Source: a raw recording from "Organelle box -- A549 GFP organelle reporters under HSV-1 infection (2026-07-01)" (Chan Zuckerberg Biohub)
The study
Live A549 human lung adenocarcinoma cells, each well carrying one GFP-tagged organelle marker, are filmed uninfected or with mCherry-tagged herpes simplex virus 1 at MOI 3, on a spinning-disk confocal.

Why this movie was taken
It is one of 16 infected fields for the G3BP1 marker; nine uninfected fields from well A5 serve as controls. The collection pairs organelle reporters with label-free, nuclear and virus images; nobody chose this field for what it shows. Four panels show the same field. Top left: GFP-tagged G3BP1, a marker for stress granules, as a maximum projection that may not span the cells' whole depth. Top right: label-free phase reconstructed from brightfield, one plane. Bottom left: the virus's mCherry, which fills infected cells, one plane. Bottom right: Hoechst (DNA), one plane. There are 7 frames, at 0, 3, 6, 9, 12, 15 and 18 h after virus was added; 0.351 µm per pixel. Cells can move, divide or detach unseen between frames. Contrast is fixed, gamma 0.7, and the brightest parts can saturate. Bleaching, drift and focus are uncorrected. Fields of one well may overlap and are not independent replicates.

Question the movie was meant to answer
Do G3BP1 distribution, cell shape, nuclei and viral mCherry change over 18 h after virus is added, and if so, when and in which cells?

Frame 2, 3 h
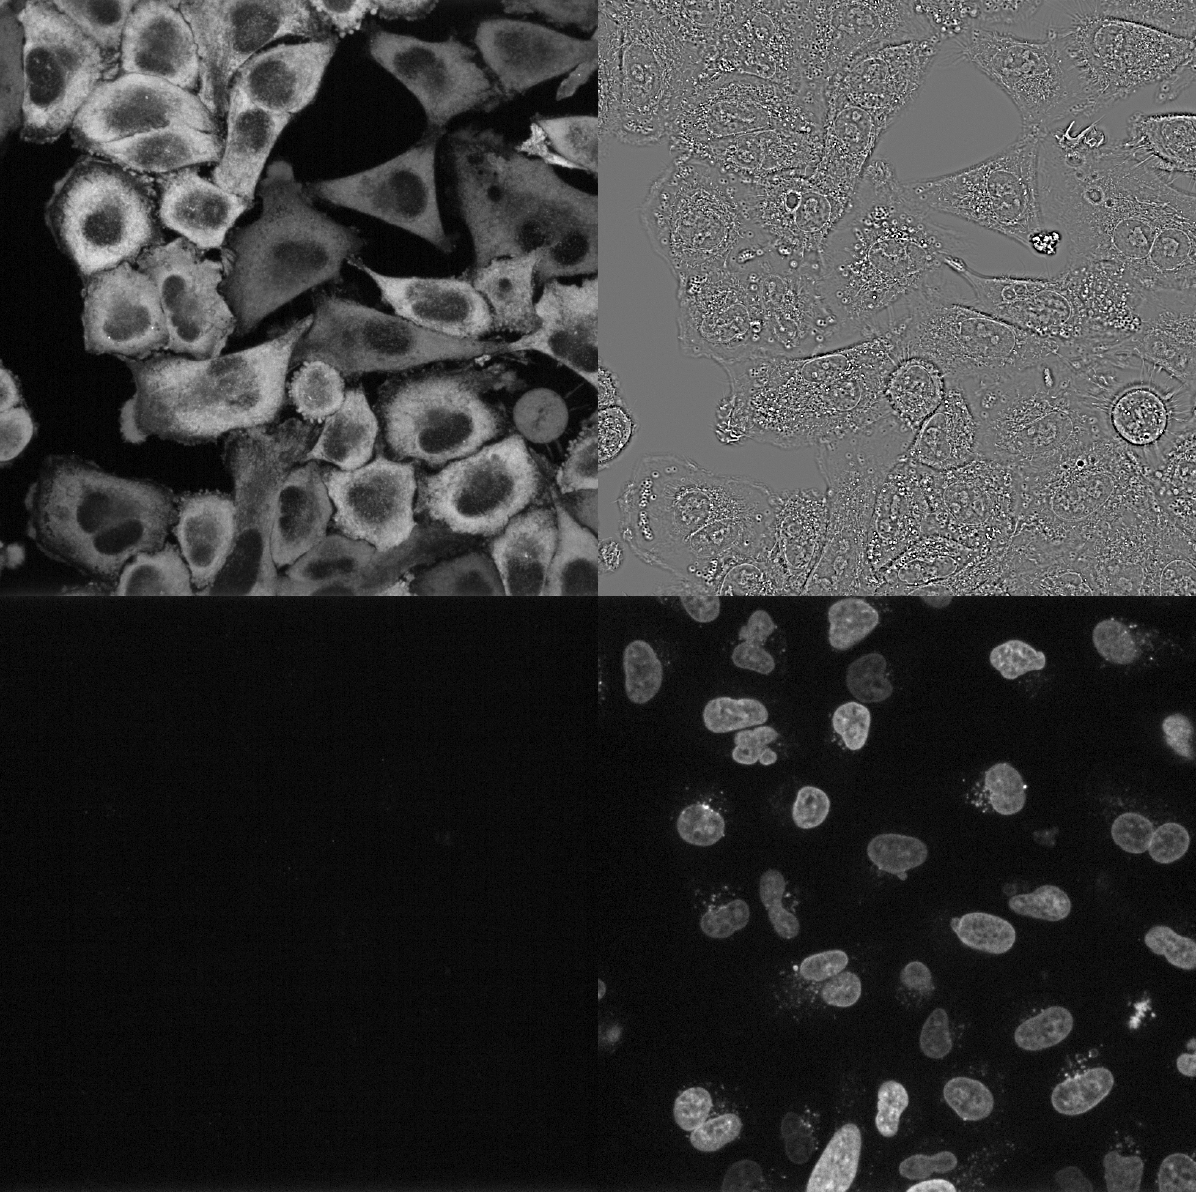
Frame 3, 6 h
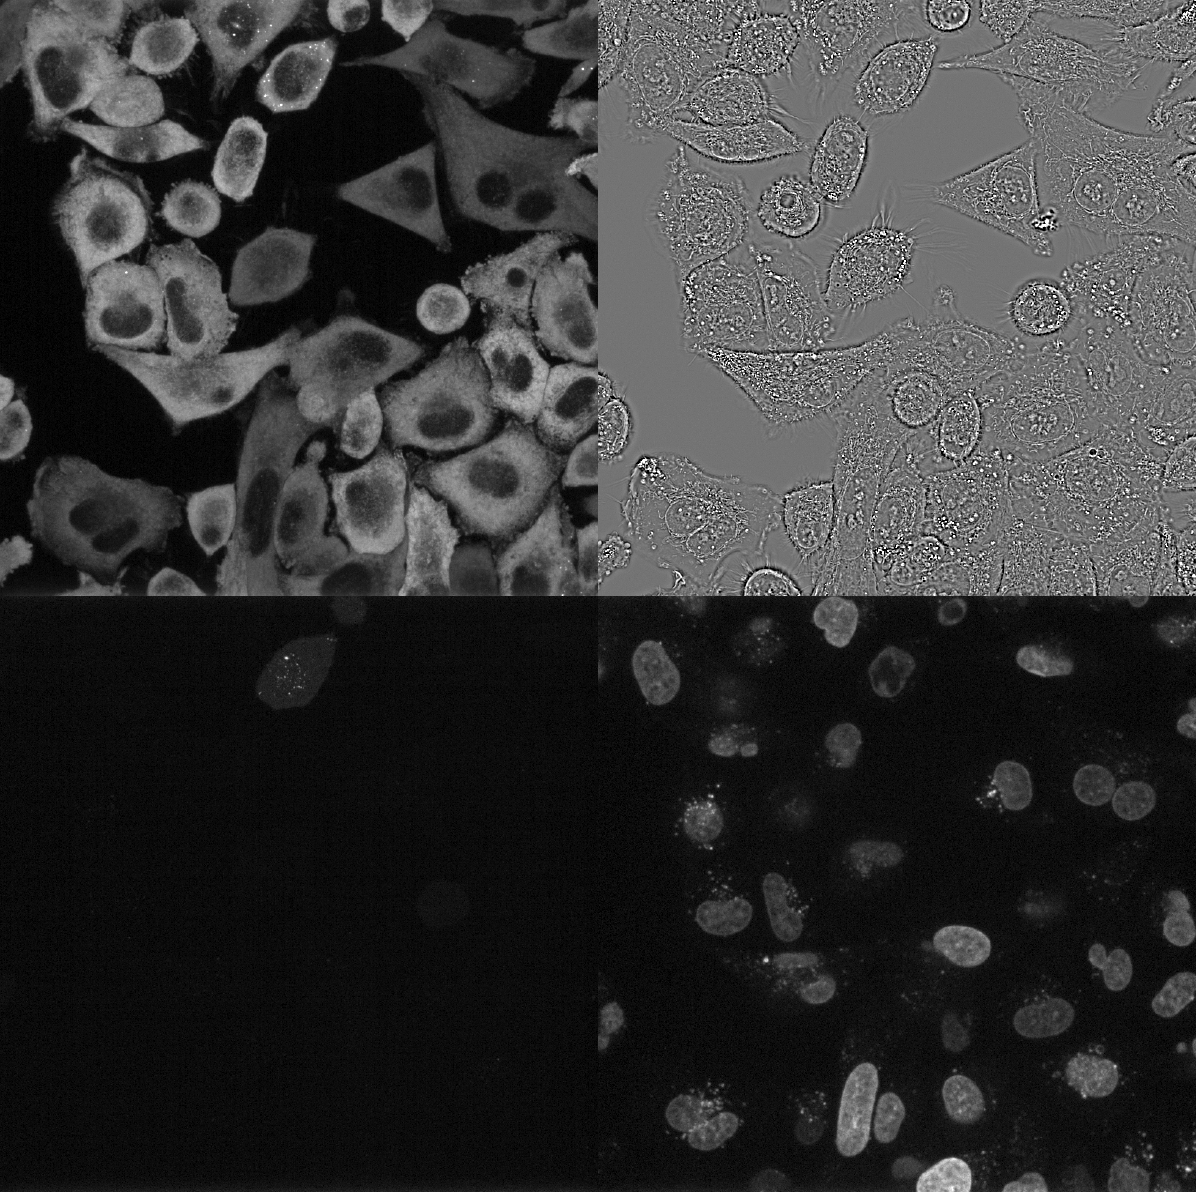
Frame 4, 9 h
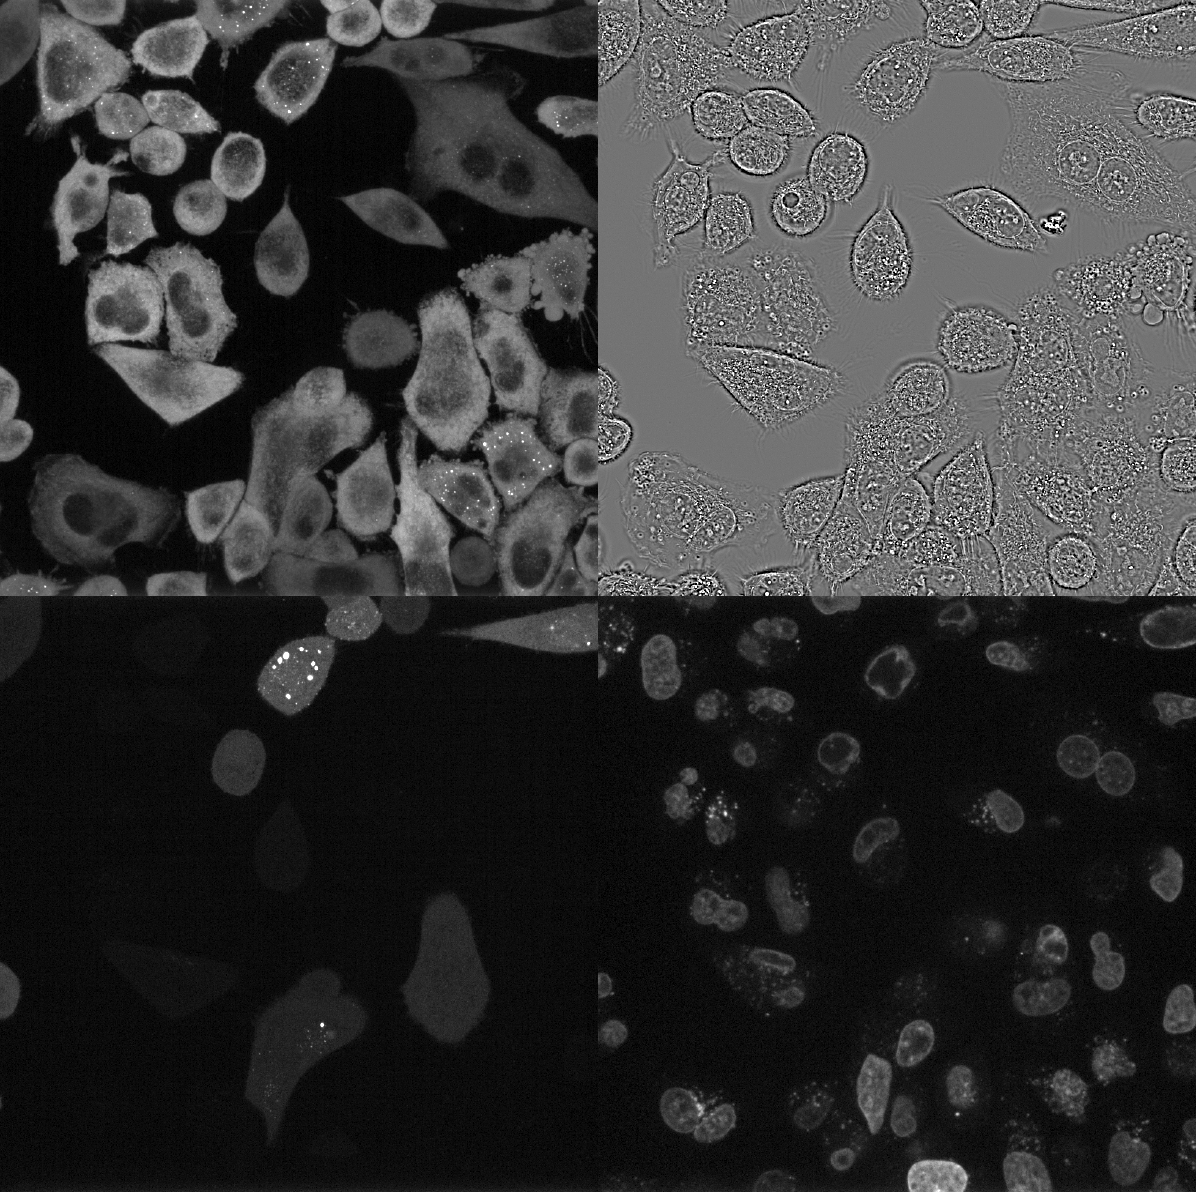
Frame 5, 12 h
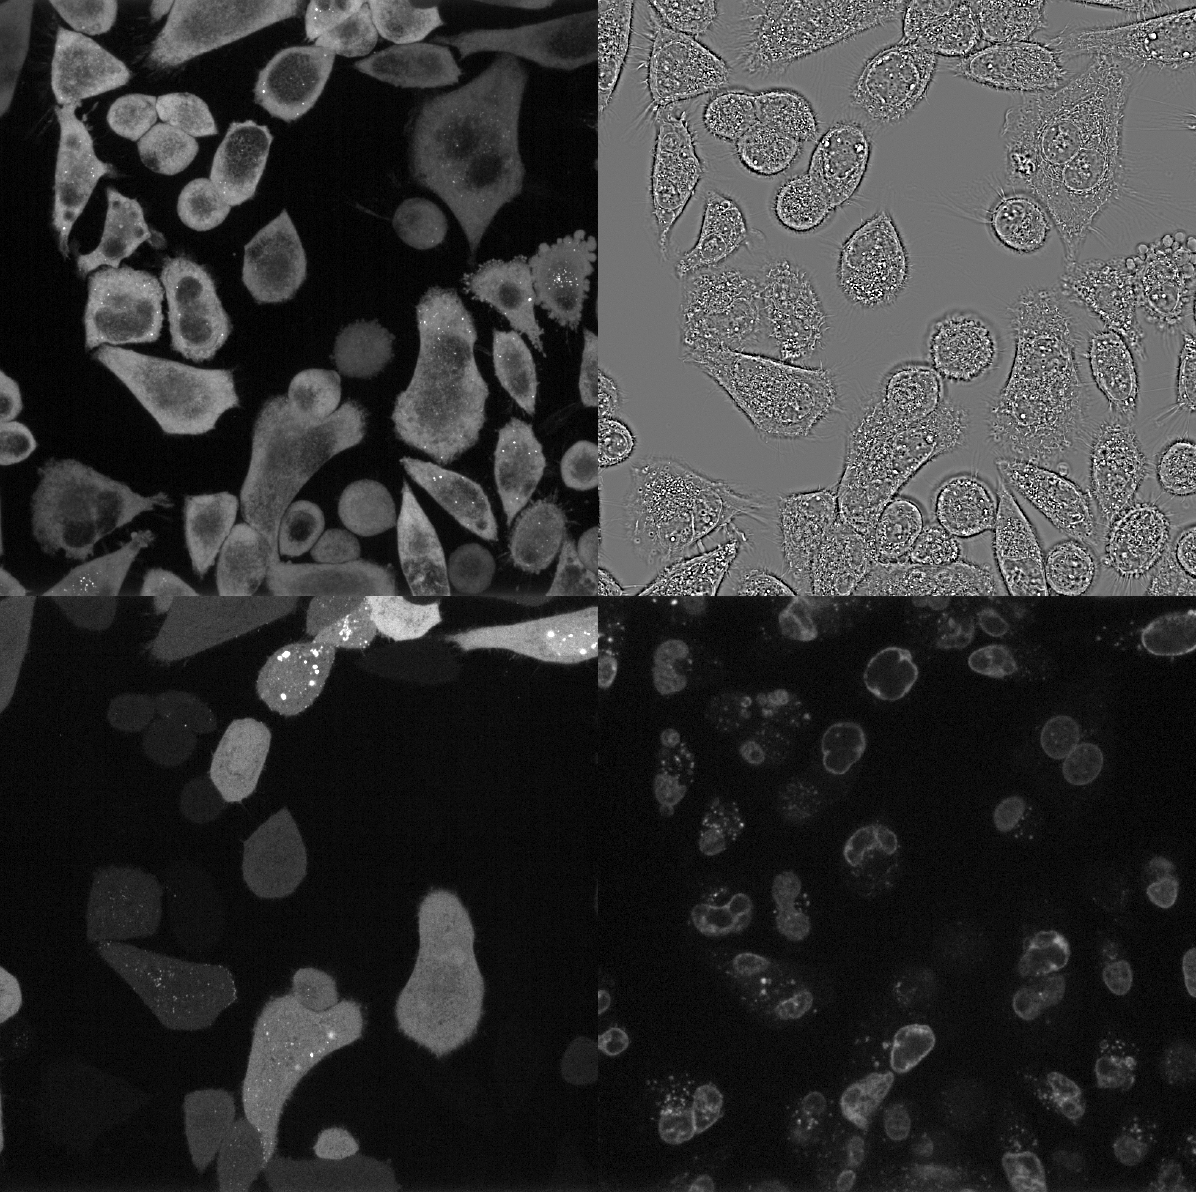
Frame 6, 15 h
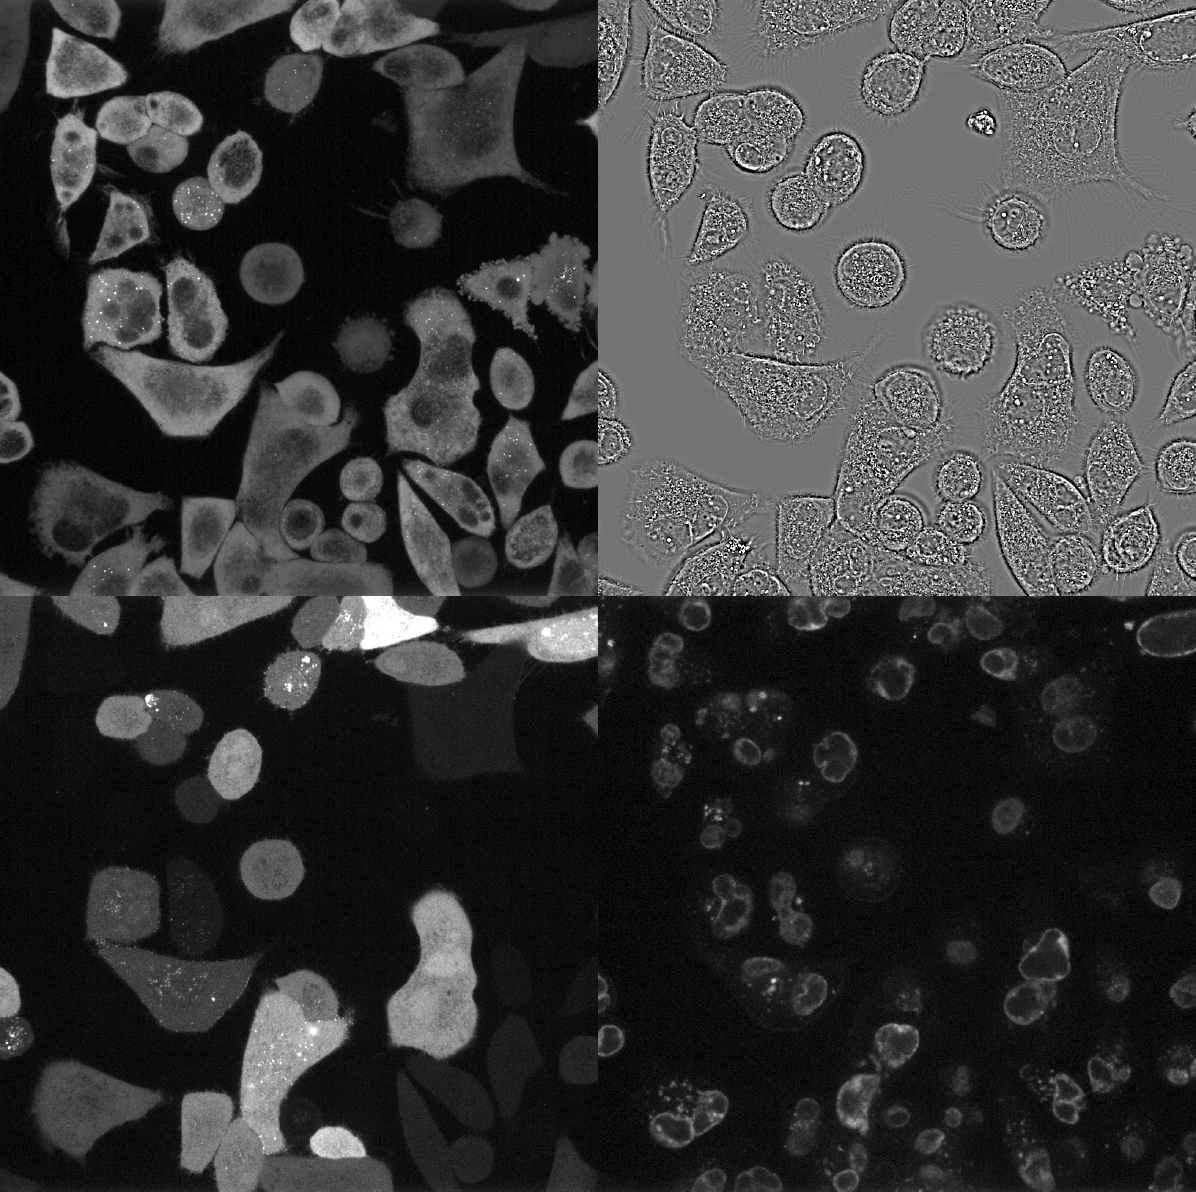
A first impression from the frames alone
G3BP1 condensation precedes overt viral mCherry, and nuclear hollowing follows. Seen: many bright cytoplasmic G3BP1 dots at 9 h without detectable mCherry, chromatin moving to the rim at 12 h, faint mCherry by 15 h. The order is condensation, then chromatin change, then reporter. Established: HSV-1 encodes functions that oppose stress granules. Inference: these may mark a short stage before the viral block is complete, or cells in which reporter synthesis is itself stalled. The pair are probably sisters, so the event may count once.

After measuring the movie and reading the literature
Stress-granule-like dots can precede herpes reporter signal
In one well of herpes-infected lung cells, 17 of 22 cells with bright dots of the stress-granule protein G3BP1 at 9 hours did not yet show the virus's red marker, and 13 of the 15 of these that could be followed showed it by 18 hours; what the dots are, and why they form, was not tested.

What is missing comes first: no immediate-early viral marker, second granule marker or translation read-out exists here, frames are 3 h apart, and each condition is one well. Cause and granule identity are therefore untested.

G3BP1 is a core stress-granule protein. HSV-1 is reported to suppress stress granules, which are described chiefly in vhs-defective infections. The reader saw two cells with G3BP1 dots at 9 h without viral mCherry.

The dots are real. A single smooth cell at 6 h is replaced at 9 h by two with 14 and 15 clustered dots. mCherry is then at background, faint at 12 h and clear at 15 h. The pair is probably one division, so one event. The nucleus was already mottled at 6 h, before dots; only the hollow nucleus, at 12 h, follows them. Dots remain at 18 h beside mCherry.

Dotted cells occur in 4 of 4 infected fields. In 2 uninfected fields no nucleus has four dots, with one marginal cluster by another method. At 9 h 17 of 22 dotted nuclei are mCherry-negative against 95 of 190 others (p = 0.022); at 12 h, 15 of 22 against 34 of 196. By 18 h 13 of 15 linked dotted negatives have turned positive.

Against a general sequence: at 6 h there is no association (p = 1.0); non-dotted negatives turn on as well (96% of 84 by 18 h); at 15 h 9 of 13 dotted nuclei are positive; at 18 h 175 of 273 dots lie in bright mCherry area. Dots thus tend to come early but are neither necessary nor confined to that time. A delay of infection in dotted cells appears at 9 h (5 of 15 against 63% of 78 positive 3 h later) but not at 6 h (3 of 8 against 42% of 142).

Could processing produce this? The GFP maximum projection can stack dots from several depths and may miss part of a rounded cell, so dots in round, mCherry-positive cells could be undercounted, which would exaggerate the contrast. mCherry and Hoechst are single planes, so faint reporter or chromatin outside the plane is missed. Size reduction and gamma limit small-dot detection. None of these readily explains discrete dots in infected but not uninfected fields under the same processing, and bleed-through was excluded.

Nearest opened paper: HSV-1 induces GFP-G3BP1 puncta in HT1080 cells at 24-36 h. What is left as new is earlier dots in A549 timed against a reporter in the same cells. RNase L bodies and bystander granules remain open. A new case of a known kind.

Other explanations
1. Dots mark slow or resisted infection. For: dotted negative nuclei at 9 h are positive at 12 h in 5 of 15, against 63% of 78 non-dotted; those negative at 12 h are positive by 18 h in 9 of 13, against 94% of 31. One B_5_4 cell keeps dots 9-18 h with a compact nucleus and almost no mCherry. Against: nuclei dotted at 6 h turn on like the others (3 of 8 against 42% of 142 at 9 h; 9 of 9 against 96% of 138 by 18 h); at 15 h those from 9 h are 12 of 16 against 80% of 81. Mixed: about 35% as a contributor.
2. RNase L bodies or paracrine granules. For: small punctate foci in reporter-negative cells; both described. Against pure bystander: 13 of 15 later turn positive, though bystanders could be infected later. Composition untested. RNase L bodies 25%, bystander response 10%.
3. Post-mitotic effect. For: the main pair had just divided. Against: the B_5_11 cell dotted from 6 h shows no division; controls contain mitosis yet no dotted nucleus, but control daughters were not tracked singly. 7% generally; not excluded as a trigger in this pair.
4. Well, imaging or detection artefact. Against: few dots at 0-3 h in both conditions. One well per condition and a display-based detector leave about 10%.
5. mCherry simply lags viral gene expression. About 80%, compatible with the main reading; it would make 'before mCherry' different from 'before infection'. Not testable here.

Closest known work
Nearest opened: PMC13431489. HSV-1 at MOI 1 induces G3BP1 puncta in HT1080 GFP-G3BP1 cells, increased at 24 and 36 h, needing replication, reduced by PERK or cGAS inhibition. Same: GFP-G3BP1, HSV-1, puncta. Left as new: A549 cells, dots already at 6-9 h, and their timing against a viral reporter in the same live cells.
PMC4810271 (opened in part), review: stress granules not seen to accumulate with HSV-1 F and KOS, but form late with vhs-defective HSV-1. vhs status of this virus is unknown.
PMC6821131 (opened in part): vhs nulls trigger PKR activation and stress granules.
PMC7008361 (opened in part): small G3BP1-positive RNase L bodies in A549 after dsRNA; similar look, different trigger.
PMC8976915 (opened in part): paracrine G3BP1 granules in bystander cells in calicivirus infection.
PMC6570482 (opened in part): antiviral signalling in wild-type HSV-1 infection confined to rare abortively infected ICP4-negative cells; no G3BP1 read-out in the passages read.
PMC6052315 (HSV-1 VHS and stress granules): could not be opened, an important gap.

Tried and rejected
A first spot detector counted nuclear and edge texture and gave equal or higher counts in controls; replaced by a ratio to local bright cytoplasm that finds the visible dots in the pair. A threshold-robustness run for that detector returned no output, so results rest on one threshold. The Hoechst rim index was noisy, with undefined medians in some frames; from 9 to 18 h it rises alike in dotted (0.94 to 1.18) and non-dotted (1.02 to 1.23) negative nuclei, so it does not show dots leading hollowing. The mCherry cut of 16 checks of 190 non-dotted nuclei positive at 6 h, more than seems visible by eye in the two fields viewed; brighter image edges may cause some. Nearest-nucleus links were not hand-checked; p values treat cells as independent, which they are not, and are uncorrected for several time points.

